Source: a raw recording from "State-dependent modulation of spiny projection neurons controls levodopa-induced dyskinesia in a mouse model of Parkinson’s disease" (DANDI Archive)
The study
The authors ask how dopamine loss and later levodopa treatment change acetylcholine release in mouse striatum and its control by dopamine D2 receptors, comparing unlesioned, 6-OHDA-lesioned and lesioned, levodopa-treated mice.

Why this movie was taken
It is one of many regions in that comparison, not chosen for its content. The male wild-type mouse was lesioned on one side, made dyskinetic with levodopa, and sliced 24-48 h after the last dose (off-state). Two-photon imaging of dorsolateral striatum in a 280 µm sagittal slice; virally expressed GRAB-ACh3.0 brightens with extracellular acetylcholine. Four columns are separate trials at one site: no drug, 50 nM dopamine, 10 µM quinpirole (D2 agonist), 10 µM sulpiride (D2 antagonist), the last three filmed 13, 22 and 34 min after the first; washout is not stated. Top: smoothed fluorescence. Bottom: dF/F from each trial's pre-stimulus mean, more heavily smoothed, -10% black to +33% white. One 1 ms, 0.3 mA pulse at 2.9 s, electrode about 200 µm away, out of view. 44 frames, about 0.2 s each, scanned line by line, so a straight band just after the pulse can be a scan artefact. 0.173 µm per displayed pixel. Motion, bleaching and detector background uncorrected; the field can shift between trials.

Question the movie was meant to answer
Does fluorescence change after the pulse, by how much and for how long, and does this differ between bath conditions?

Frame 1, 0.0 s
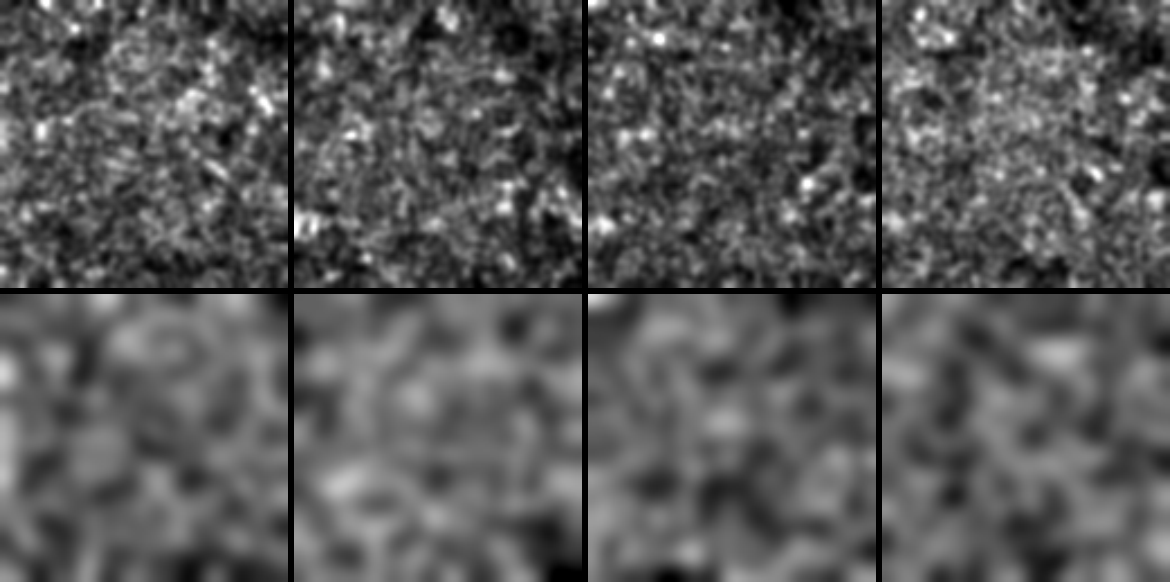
The sensor is sampling acetylcholine across about 50 µm of dorsolateral striatal neuropil. Here a small population of cholinergic interneurons supplies a dense axonal web, and acetylcholinesterase quickly clears what it releases. GRAB-ACh3.0, a membrane-bound sensor built on a muscarinic receptor, brightens when it binds that transmitter. In normal striatum, dopamine acts on D2 receptors on these interneurons, slowing their firing and reducing release from their axons. The 6-OHDA lesion should have removed most dopamine axons here, and the levodopa course then exposed the surviving circuit to repeated dopamine surges.

The coming pulse should depolarise cholinergic axons directly. Dopamine and quinpirole test whether D2 receptors can still restrain that release, while sulpiride tests whether any residual D2 tone does so.

For now the tissue is unstimulated in all four trials. Sensor-bearing membrane forms a fine granular mesh, with dim gaps that are probably unlabelled cell bodies, vessels or fibre bundles. The dF/F patches differ between trials and look like noise rather than local release. Overall dF/F sits 6-8% above the pre-stimulus mean in every trial, which bleaching at the start of imaging could explain. Because each trial is normalised to itself, these maps cannot compare resting acetylcholine between drugs.

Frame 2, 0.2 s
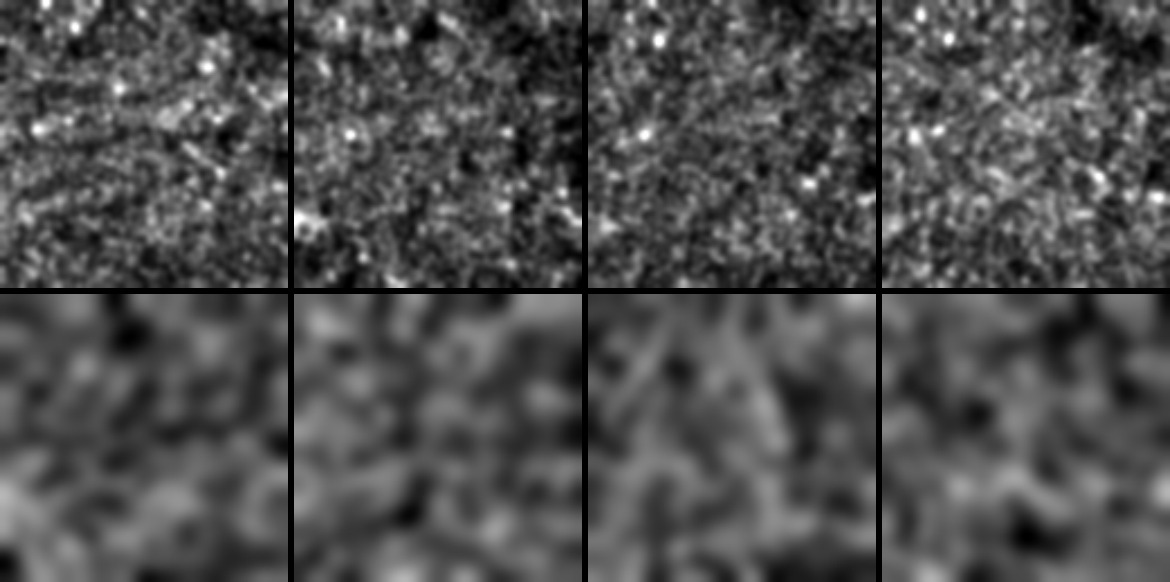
The cholinergic network is still unstimulated, and none of the four trials shows a release event. Mean fluorescence instead falls by 2-4% in every trial within 0.2 s. A loss of similar size in all four baths, including those that activate or block D2 receptors, looks like bleaching or sensor photochemistry at the start of scanning rather than falling acetylcholine tone, although a drug-independent fall in tone cannot be excluded.

The dF/F patches have rearranged in the same step, with the brighter ones at 0 s mostly gone and others elsewhere. In other slice preparations GRAB-ACh3.0 takes about a second or more to dim after electrically evoked release (PMC9363114), so a real local event should linger into the next frame. This supports reading the patches, and the faint oblique streaks in the quinpirole trial, as noise.

Several bright puncta in the raw fluorescence do stay put, especially in the three later trials. They are probably sensor-rich membrane or autofluorescent deposits rather than active release sites.

Cholinergic interneurons often fire spontaneously in slices, so a steady acetylcholine tone may be present. A constant level would be absorbed into each trial's baseline, so this quiet does not show that the interneurons are silent.

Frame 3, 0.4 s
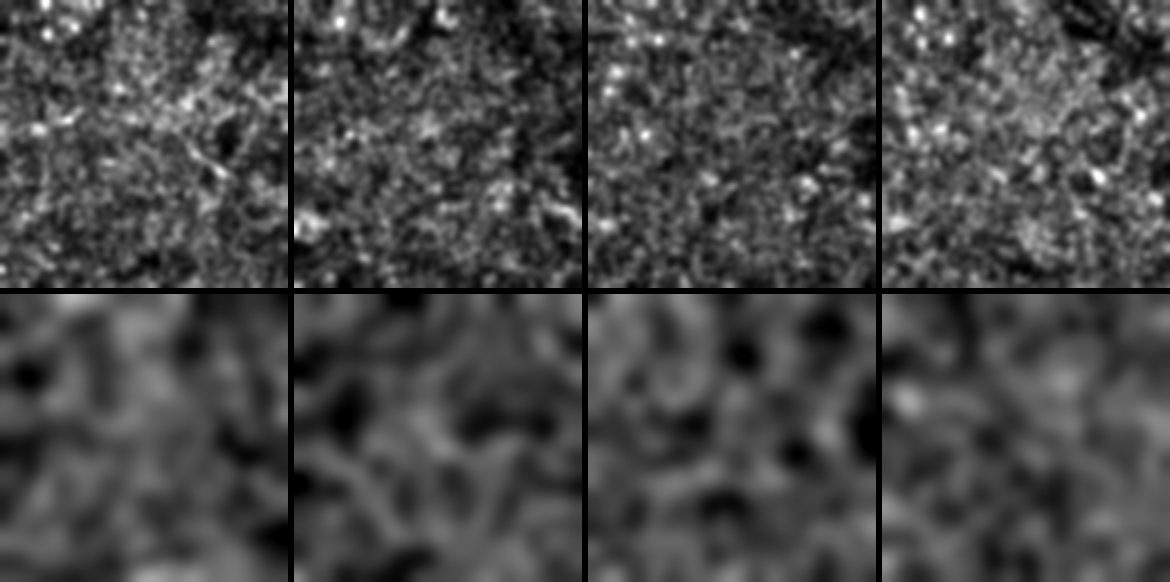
The cholinergic axons show no sign of a release event in any trial, and with the pulse still 2.5 s away none would be evoked yet. The oblique dF/F streaks in the quinpirole trial have vanished within one frame, and a similar streak now crosses the dopamine trial. Acetylcholine release lingering on the sensor should not hop about like this, so noise remains the better reading, with slight movement of labelled processes a possible contributor.

What persists is anatomy. In the no-drug trial, a thin sensor-bearing process that was already faintly visible is now clearer beside a small dim gap. It is probably a stretch of dendrite or axon, though its cell type cannot be told. A dim zone near one corner recurs in all four trials, suggesting the same sensor-poor structure, perhaps a vessel, fibre bundle or unlabelled soma, and roughly the same site. These fixed features reflect where the sensor sits, not where acetylcholine is released.

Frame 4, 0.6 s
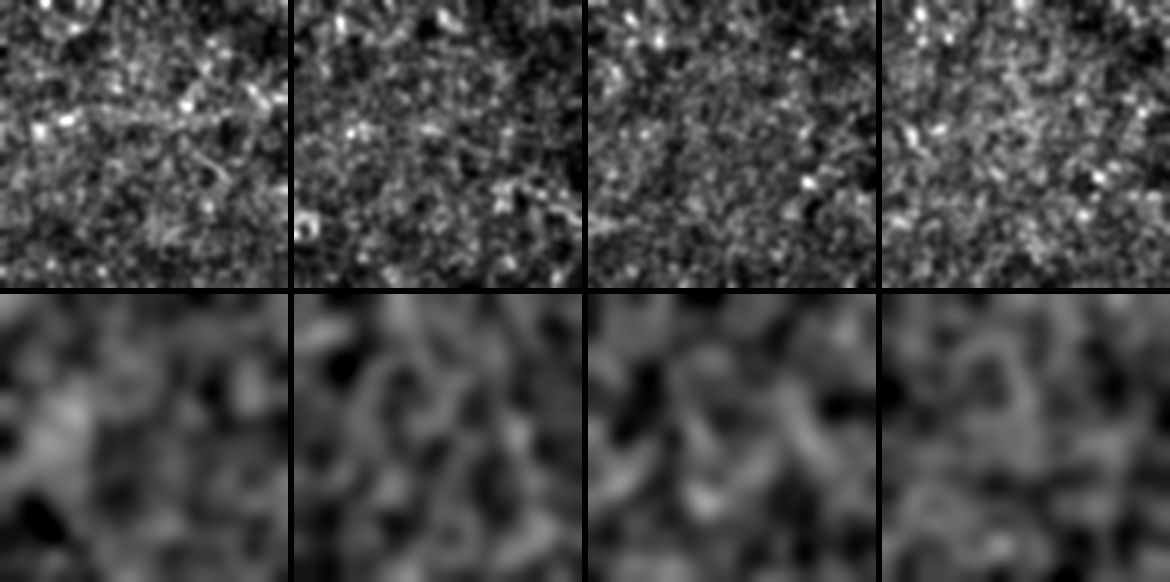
The acetylcholine signal is still at baseline in all four trials, with no tissue-wide rise or fall. The most noticeable change is in the no-drug trial, where a dF/F patch roughly 10 µm across has brightened near one edge. A spontaneously active cholinergic axon could in principle produce this. However, the patch overlies stable bright puncta that also look a little brighter in the raw fluorescence, so a slight focus shift or photon noise is at least as likely. If acetylcholine caused it, the sensor's slow dimming should carry it into the next frame.

The new oblique streaks under quinpirole do not continue those of the previous frame, so they add no evidence of release.

Also in the no-drug trial, a thin sensor-bearing process now seems to link several puncta across the neuropil. Some puncta may therefore be swellings or bright stretches of labelled neurites, though their cell type remains unknown.

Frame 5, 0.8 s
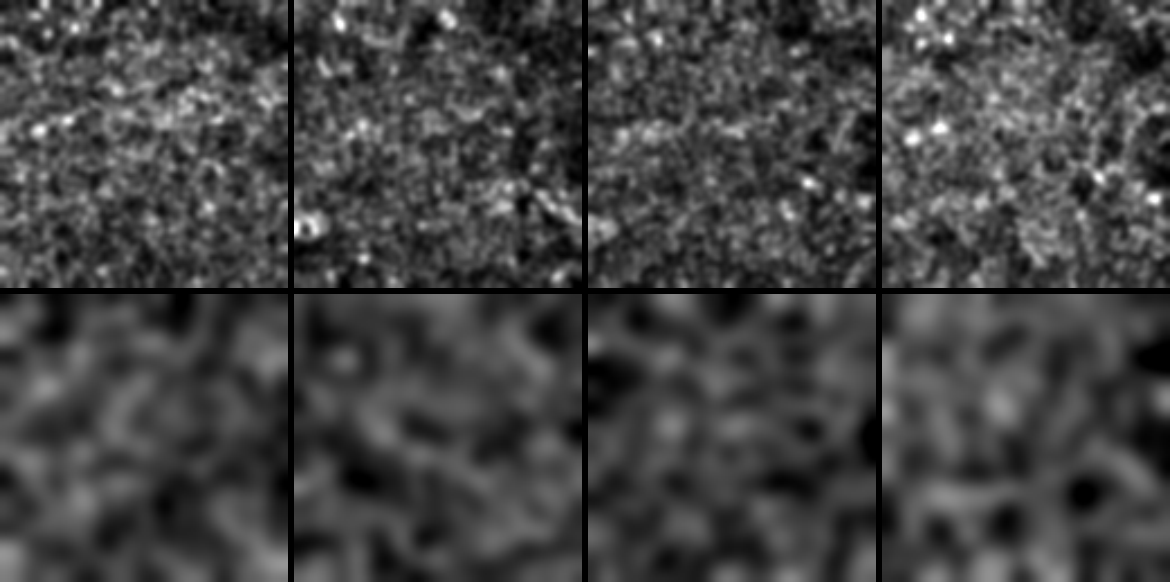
Acetylcholine release remains undetectable in all four trials, and the one candidate event has failed its test. The broad no-drug dF/F patch from 0.6 s has largely faded within one frame, faster than expected from published sensor kinetics if acetylcholine had loaded the sensor there. Several puncta along the thin process in that trial dimmed in the raw fluorescence at the same time, and the process itself is harder to follow. Photon noise therefore explains the patch better than a spontaneously firing cholinergic axon.

The quinpirole streaks have also dissolved. Under sulpiride, dim gaps near one edge look more distinct and partly match dark dF/F spots. The tissue stays in place to within 0.1 µm, so noise over these sensor-poor structures is likelier than membrane moving around them.

In the dopamine trial, a ring about 4 µm across with a dark centre persists and is clearer. It could be membrane around a large process seen in cross-section, but its identity is unknown and it gives no evidence of release.

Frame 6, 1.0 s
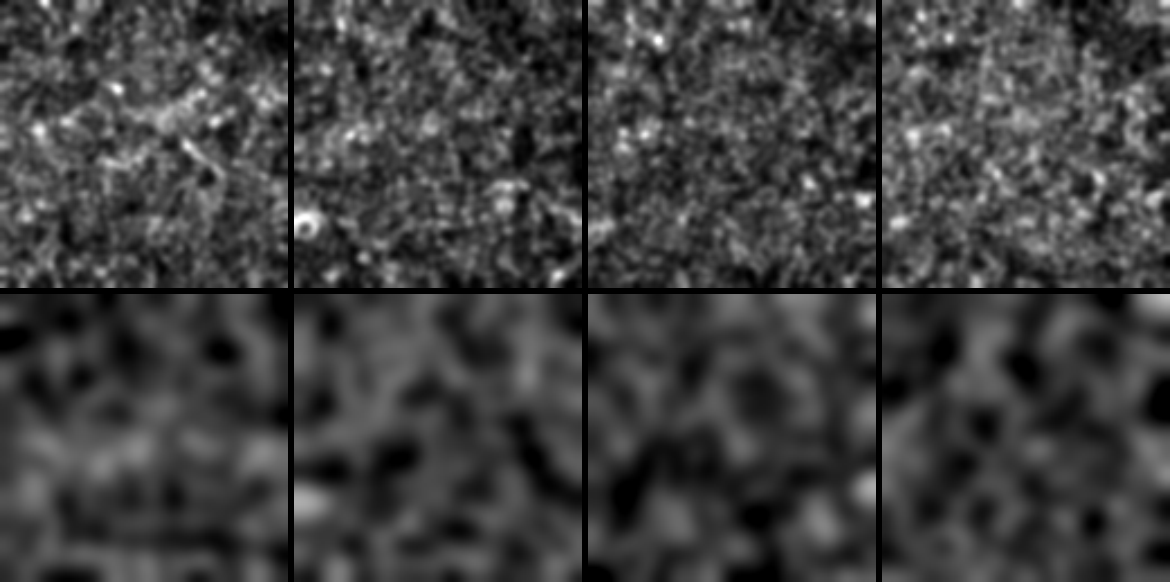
The cholinergic axons still show no release event in any trial, and the pulse remains almost 2 s away. Under sulpiride, the central dF/F patch and curved bands of 0.8 s have broken up within one frame and the field mean drops by about 3%. The other three trials have faded by a similar total since the start, so this step belongs to the early dimming common to every bath, with some noise on top, rather than to acetylcholine clearing under D2 blockade.

The brightest new spots mostly sit on fixed anatomy. In the dopamine trial, the small ring has brightened along with a dF/F spot over it, and under quinpirole an edge punctum has done the same. Release onto those membranes is possible, but photon noise, which is largest on bright structures, would do this too, and persistence into the next frame would help separate them.

Without drug, the thin process beside the dim gap is clear again. Its repeated fading and return suggests a neurite close to the detection limit rather than one changing its activity.

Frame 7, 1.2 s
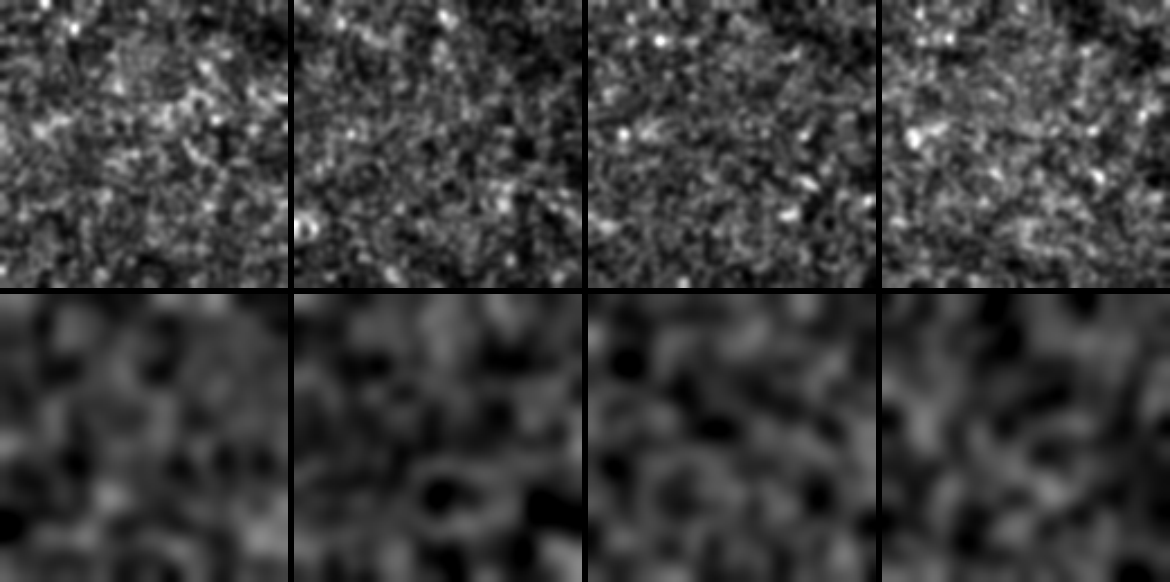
The cholinergic axons remain without a detectable release event in all four trials, and both spots left open at 1.0 s have failed the persistence test. In the dopamine trial, the small membrane ring is still in place but dimmer, and the dF/F spot over it is gone. The quinpirole edge punctum has faded the same way. Acetylcholine bound to the sensor would probably have left some signal 0.2 s later, so photon noise or a slight focus shift explains both better.

Under sulpiride, a short curved stretch of neuropil and a long-standing punctum are brighter in both raw fluorescence and dF/F. With D2 receptors blocked, spontaneous release is conceivable, but these rises are no larger than earlier flicker and other spots in the same trial have vanished. They do not yet suggest that residual D2 tone was restraining the interneurons.

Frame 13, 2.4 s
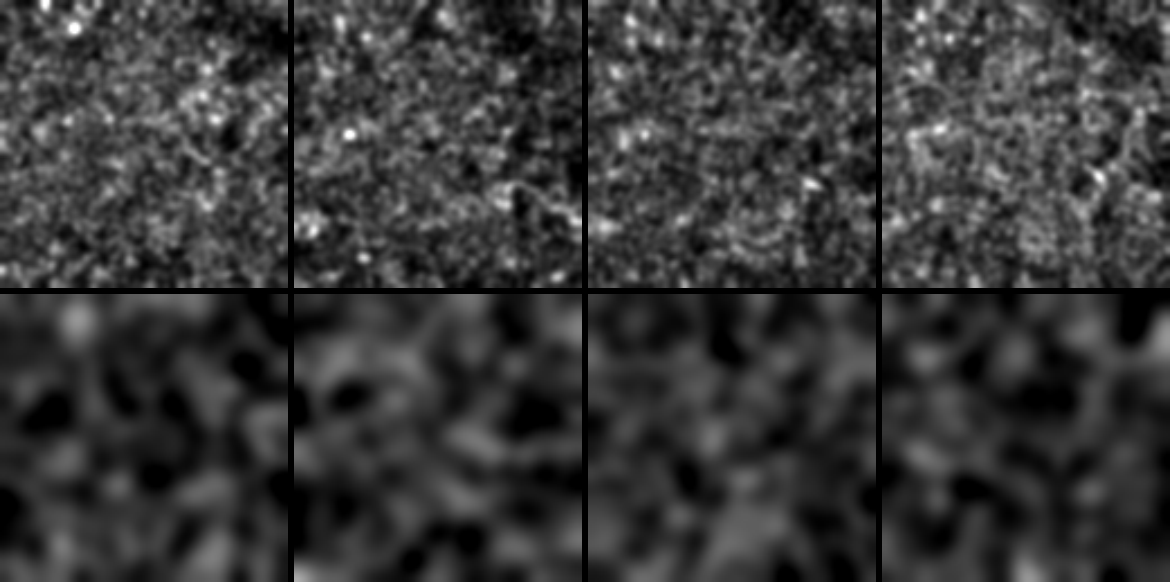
The cholinergic axons show no detectable release in any trial up to about half a second before the pulse. The sulpiride candidate from 1.2 s did not last: its dF/F rise was gone by 1.4 s, so there is still no sign that D2 blockade has unleashed spontaneous release. Under quinpirole, a broad dF/F arc at 2.2 s likewise broke up by 2.4 s, too quickly for slow sensor dimming.

Cholinergic interneurons in slices often fire a few spikes per second, so some probably fired during this interval. If so, their release was too sparse, too unsynchronised or too small to rise above the noise here. A pulse that recruits many axons together should be easier to detect.

Labelled neurites account for the repeatable detail. In the dopamine trial, a kinked process near one edge recurs throughout, and the small ring stays beside the opposite edge. Without drug, one long-standing punctum now brightens with its dF/F spot, but a single frame cannot establish release.

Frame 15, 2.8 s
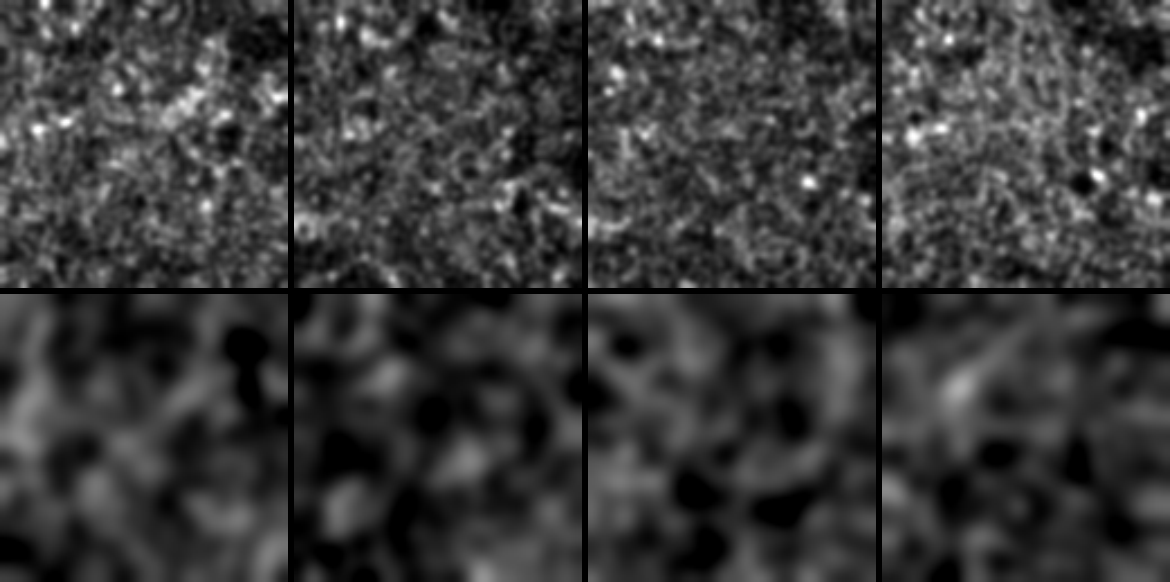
The cholinergic axons reach the pulse with no clear release in any trial, so this is the baseline against which evoked acetylcholine must be judged: the field mean of each trial now varies by only about 0.5-1% from frame to frame. The no-drug punctum left open at 2.4 s had lost its dF/F spot by 2.6 s, which argues against acetylcholine held on the sensor. Without drug, elongated dF/F bands now appear, one over puncta that have brightened beside the small dim gap. Local spontaneous release is possible, but the bands are no stronger than earlier noise patches. The sulpiride trial's new bright dF/F patch was absent 0.2 s earlier and is equally unproven.

Under quinpirole, one punctum stays bright across the interval while a bright one in the dopamine trial fades away, showing that single puncta are poor guides to release. A credible response should instead raise fluorescence across much of the neuropil and then decay over several frames.

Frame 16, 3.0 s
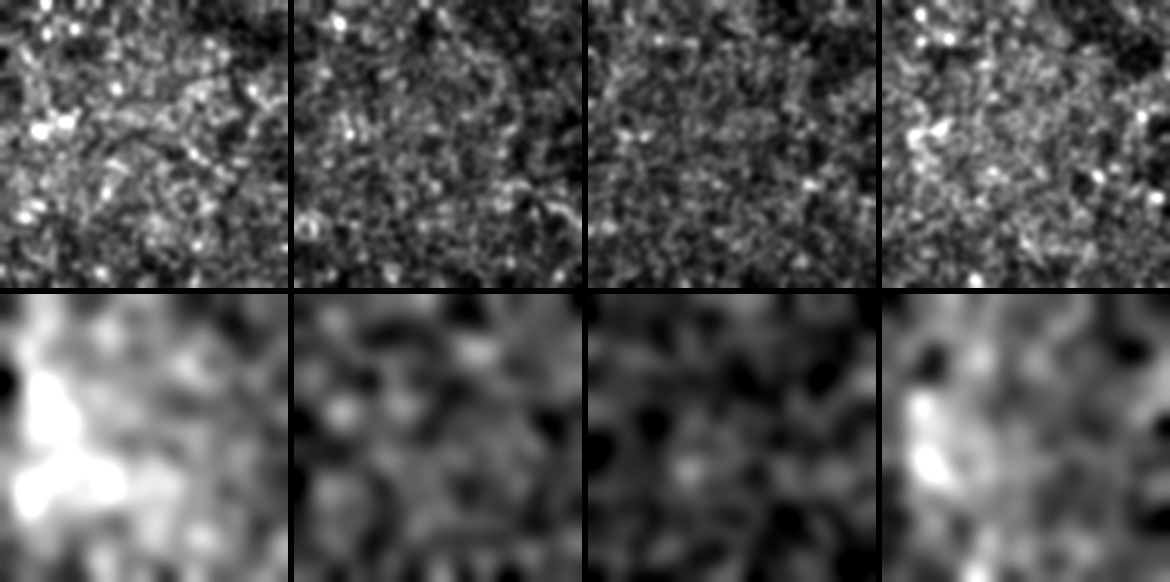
The pulse has released acetylcholine from cholinergic axons in three of the four trials. Averaged over the field, sensor fluorescence rises about 18% without drug, 10% under sulpiride and 4% under dopamine, all well beyond the roughly 1% flicker seen before. Quinpirole gives no rise. No-drug dF/F passes the +33% display limit over an irregular area, and several puncta brighten with the surrounding neuropil.

The strong side-to-side gradient without drug and under sulpiride is mainly time, not anatomy. The lines scanned first sit nearer baseline, the next lines carry the peak, and later lines fall smoothly to about 4-6%. Acetylcholine signal therefore seems to peak within about 40 ms and decay through most of this 0.2 s scan. The same profile in other mice of this study supports that reading. At right angles to it, a band across the middle of the field responds most without drug and, less clearly, under sulpiride, so release or axon density may also be genuinely uneven.

D2 receptors suppress interneuron firing and reduce acetylcholine release from their terminals (PMC13201114). Weak release under 50 nM dopamine and none detectable under a saturating agonist fit receptors that still work after lesion and levodopa. The response's recovery under sulpiride argues against simple rundown. Its failure to exceed the no-drug response gives no sign of residual D2 tone, although trial order, bleaching and uncertain washout weaken that comparison.

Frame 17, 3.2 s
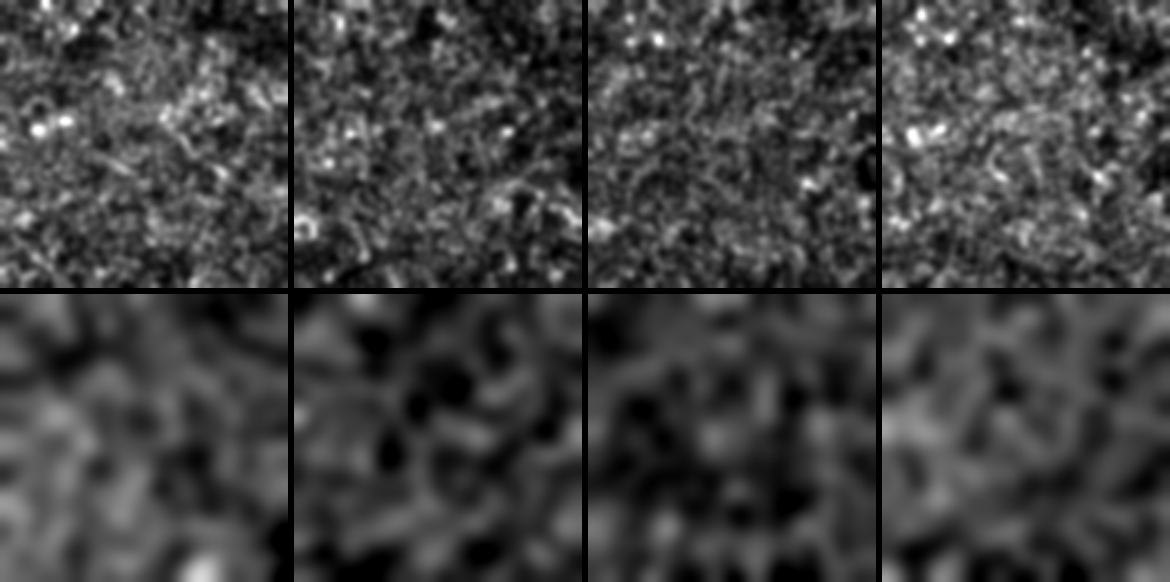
Acetylcholine is clearing fast. The field mean is now about 4.6% above its pre-pulse level without drug and 3.4% under sulpiride, while dopamine is back within 1% and quinpirole still shows no rise. The remnant is again graded in scan order, from about 8% in the first lines to 1-2% in the last, continuing the fall seen in the previous scan. Together the two scans suggest a decay time constant of roughly 0.1 s.

A brief volley of release, then hydrolysis by acetylcholinesterase and diffusion, could produce this. Published slice recordings with this sensor found slower dimming, 0.9-3.7 s after electrical stimulation (PMC9363114), and this movie does not explain the difference. A stimulus artefact is unlikely: the pulse lasts 1 ms, yet the signal spans a whole scan and runs into the next, and the same pulse left no trace under quinpirole. Because evoked signal fades this quickly here, single-frame disappearance is only weak evidence against the small earlier candidates.

The new bright spot at the no-drug edge stands alone and is unproven. The no-drug pair of puncta stays bright as dF/F collapses, so much of their brightness is fixed structure rather than bound acetylcholine.

